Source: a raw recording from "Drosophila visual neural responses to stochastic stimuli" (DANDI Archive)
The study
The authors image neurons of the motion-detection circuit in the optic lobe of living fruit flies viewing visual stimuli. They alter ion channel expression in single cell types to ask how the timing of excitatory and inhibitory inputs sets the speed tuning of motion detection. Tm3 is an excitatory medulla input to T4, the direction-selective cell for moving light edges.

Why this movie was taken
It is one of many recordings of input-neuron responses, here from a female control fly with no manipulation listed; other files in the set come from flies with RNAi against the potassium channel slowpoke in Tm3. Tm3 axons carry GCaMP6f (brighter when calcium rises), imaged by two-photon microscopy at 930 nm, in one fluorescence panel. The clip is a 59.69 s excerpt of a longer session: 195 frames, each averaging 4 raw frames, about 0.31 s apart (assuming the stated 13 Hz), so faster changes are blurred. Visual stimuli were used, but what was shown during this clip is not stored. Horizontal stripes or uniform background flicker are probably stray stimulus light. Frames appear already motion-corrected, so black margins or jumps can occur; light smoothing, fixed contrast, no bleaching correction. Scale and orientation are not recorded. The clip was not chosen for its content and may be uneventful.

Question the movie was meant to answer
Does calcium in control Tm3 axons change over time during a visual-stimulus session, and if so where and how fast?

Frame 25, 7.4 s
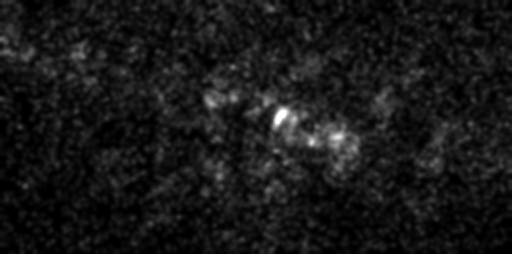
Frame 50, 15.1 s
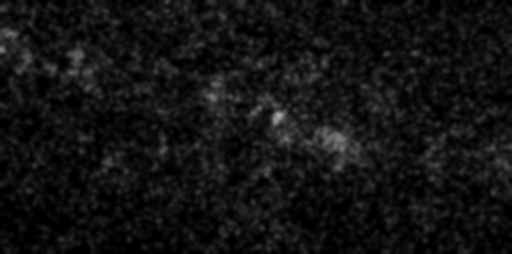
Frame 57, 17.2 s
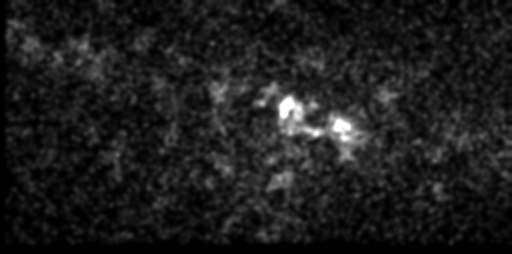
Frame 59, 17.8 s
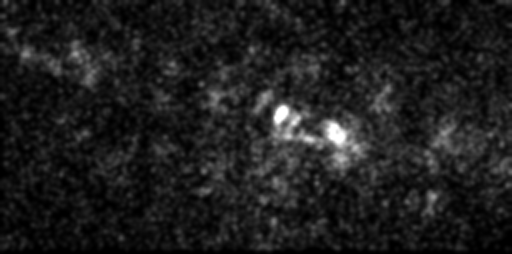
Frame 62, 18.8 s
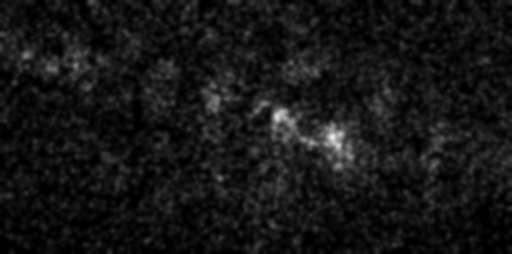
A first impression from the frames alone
Successive bouts may alternate between two response types, giving a period of about 20 s rather than 10 s. Seen: bouts 1, 3 and 5 (6.8, 26.8 and 46.8 s) open with a very bright, wide surge that includes the slanting process and neighbouring varicosities, then collapse quickly, with one side of the swelling among the last parts to stay bright. Bouts 2, 4 and 6 (17.2, 36.9 and 56.6 s) open less explosively or more slowly, and the cluster holds its signal as well as or better than the swelling (18.5, 38.8 and 57.8 s). Within-bout timing also sorts loosely: the first rebound comes about 2.1, 1.5 and 1.2 s after onset in odd bouts, against about 3.4, 2.2 and 1.9 s in even bouts. Odd onsets are 20.0 s apart and even onsets about 19.7 s apart, to within one frame. Inference: two stimulus conditions may be interleaved, for example two directions or patterns, each reaching the two sites differently. The notes left the reversals of which site outlasts the other unexplained; alternation would organise them. Only three bouts of each type exist, the rebound ranges nearly overlap, bout 4 recruits the slanting process too, and corrected shifts look larger in odd bouts, so chance or alternating focus is possible.

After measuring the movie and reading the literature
Bouts of fly visual calcium: alternation not supported
Calcium in these fly visual axons rises in six bouts about ten seconds apart and the bouts differ, but they do not follow the proposed odd-even pattern, because the sixth opens like the odd ones; six bouts are too few to rule the idea out.

Tm3 axons carry brightness-increase signals to T4, the fly's detector of moving light edges. In this control fly their calcium rose in six bouts 10.0 s apart. The first reader proposed that odd and even bouts are two types, a 20 s cycle. The decisive tests, a stimulus log and the full session, were not available, and with six bouts no parity test can go below p = 0.1.

Five of six bouts open as described: 1, 3 and 5 bright and wide, 2 and 4 weaker. Bout 6 breaks the pattern. Its slanting process peaks at 0.373, within the odd range 0.338-0.419 and well above 0.227 and 0.197. Its first 3 s correlate best with bout 3 (0.92), though part of this comes from shared frame jumps: removing shift leaves 0.63.

Evidence in favour of parity exists. Pooled regions rank the odd-even labelling first of ten (0.61 same, 0.54 opposite), and the cluster contributes more relative to the swelling in even bouts. Neither is stable. The labelling ranks 2-9 for single regions or other alignments and 3-5 with shift removed. The ratio stops sorting with a local baseline, another window or only well-registered frames, mostly because bout 3 joins the even bouts. Rebound times overlap.

None of five other movies shows a robust pattern. One RNAi fly, rec_15982812, leans towards parity with hand-set block starts, at the minimum p of 0.1, but mostly not on a regular grid. These are weak negatives: few blocks each, and one movie almost silent.

Processing could contribute. The stored frames jump 5-11 pixels at bout onsets, with black margins growing alongside, and four-frame averaging can alter an onset by a frame. Yet strength does not follow shift: bout 1 is strong at 5.0 pixels, bout 2 weak at 7.8. Focus cannot be checked.

My explanation is inferred. Each bout probably answers a block of stochastic visual stimulus with its own luminance sequence; a block beginning with brightening gives a prompt, wide surge, and others a late, smaller one. Both weak bouts were also late, by 0.25 and 0.34 s, about one frame. In rec_15982812 background light switches on for about 5 s in five complete blocks. The dataset title says "stochastic stimuli". That luminance caused the differences is untested, and the source Methods could not be read.

The nearest paper opened, PMC13211874, drives related neurons with random contrast bars but does not compare blocks. Alternation is unlikely here, not excluded, and would most simply describe the order of stimuli.

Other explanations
1. Strict alternation of two conditions (the finding), probability 0.10. For: openings of bouts 1-5; pooled rank 1/10; two cluster/swelling ratios; hand-aligned rec_15982812. Against: bout 6; ranks fall to 2-9 by region or alignment and to 3-5 with shift regressed; ratios lose sorting in other windows.

2. Discrete conditions in a non-alternating order, probability 0.10. For: slanting-process peaks form two groups, {1,3,5,6} and {2,4}. Against: grouping chosen after seeing the data, and the ratio groups differently ({1,5} low). Not testable without the log.

3. Registration, focus or averaging as main cause, probability 0.05. For: frames jump 5-11 px at onsets and the black margin grows with the jump (r 0.87), consistent with over-correction or residual motion; bouts 3 and 6 share large shifts, and regressing shift lowers their correlation from 0.92 to 0.63; 4 raw frames are averaged over different phases of each onset. Against: bout 1 is strong at 5.0 px and bout 2 weak at 7.8 px. Axial focus is not testable in one plane.

4. Behavioural state or gain, probability 0.03. Not recorded, untested.

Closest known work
Nearest opened: PMC13211874 (passages). Mi1 and C2/C3 were probed with ternary noise bars (20 Hz random contrast) to extract receptive fields. Same: stochastic stimuli and calcium in columnar visual neurons of flies. Differs: other cells, a continuous 500 s sequence, no comparison of blocks. Nothing is left as new once alternation is not supported.
PMC5435463 (passages opened): Mi1 and Tm3 give most contacts onto T4 and relay ON signals; anatomy, no bouts.
PMC8371135 (abstract only): ON/OFF responses of T5 inputs.
PMC9474608 (source): could not be opened.

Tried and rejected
Regions without re-registration (jumps up to 11 px). Autocorrelation as evidence for 20 s: 0.49 at 9.8 s, 0.62 at 20.0, 0.66 at 30.2 and 0.66 at 39.7 s, so even multiples are not favoured. First parity test in other movies: its block windows were visibly offset in some movies, so it was repeated with hand-set starts and a strict grid. Matching random sequences between flies: clips hardly overlap in raw frame number. Cluster/swelling ratio as a stable parity marker: failed with other windows and baselines. Ten literature searches.

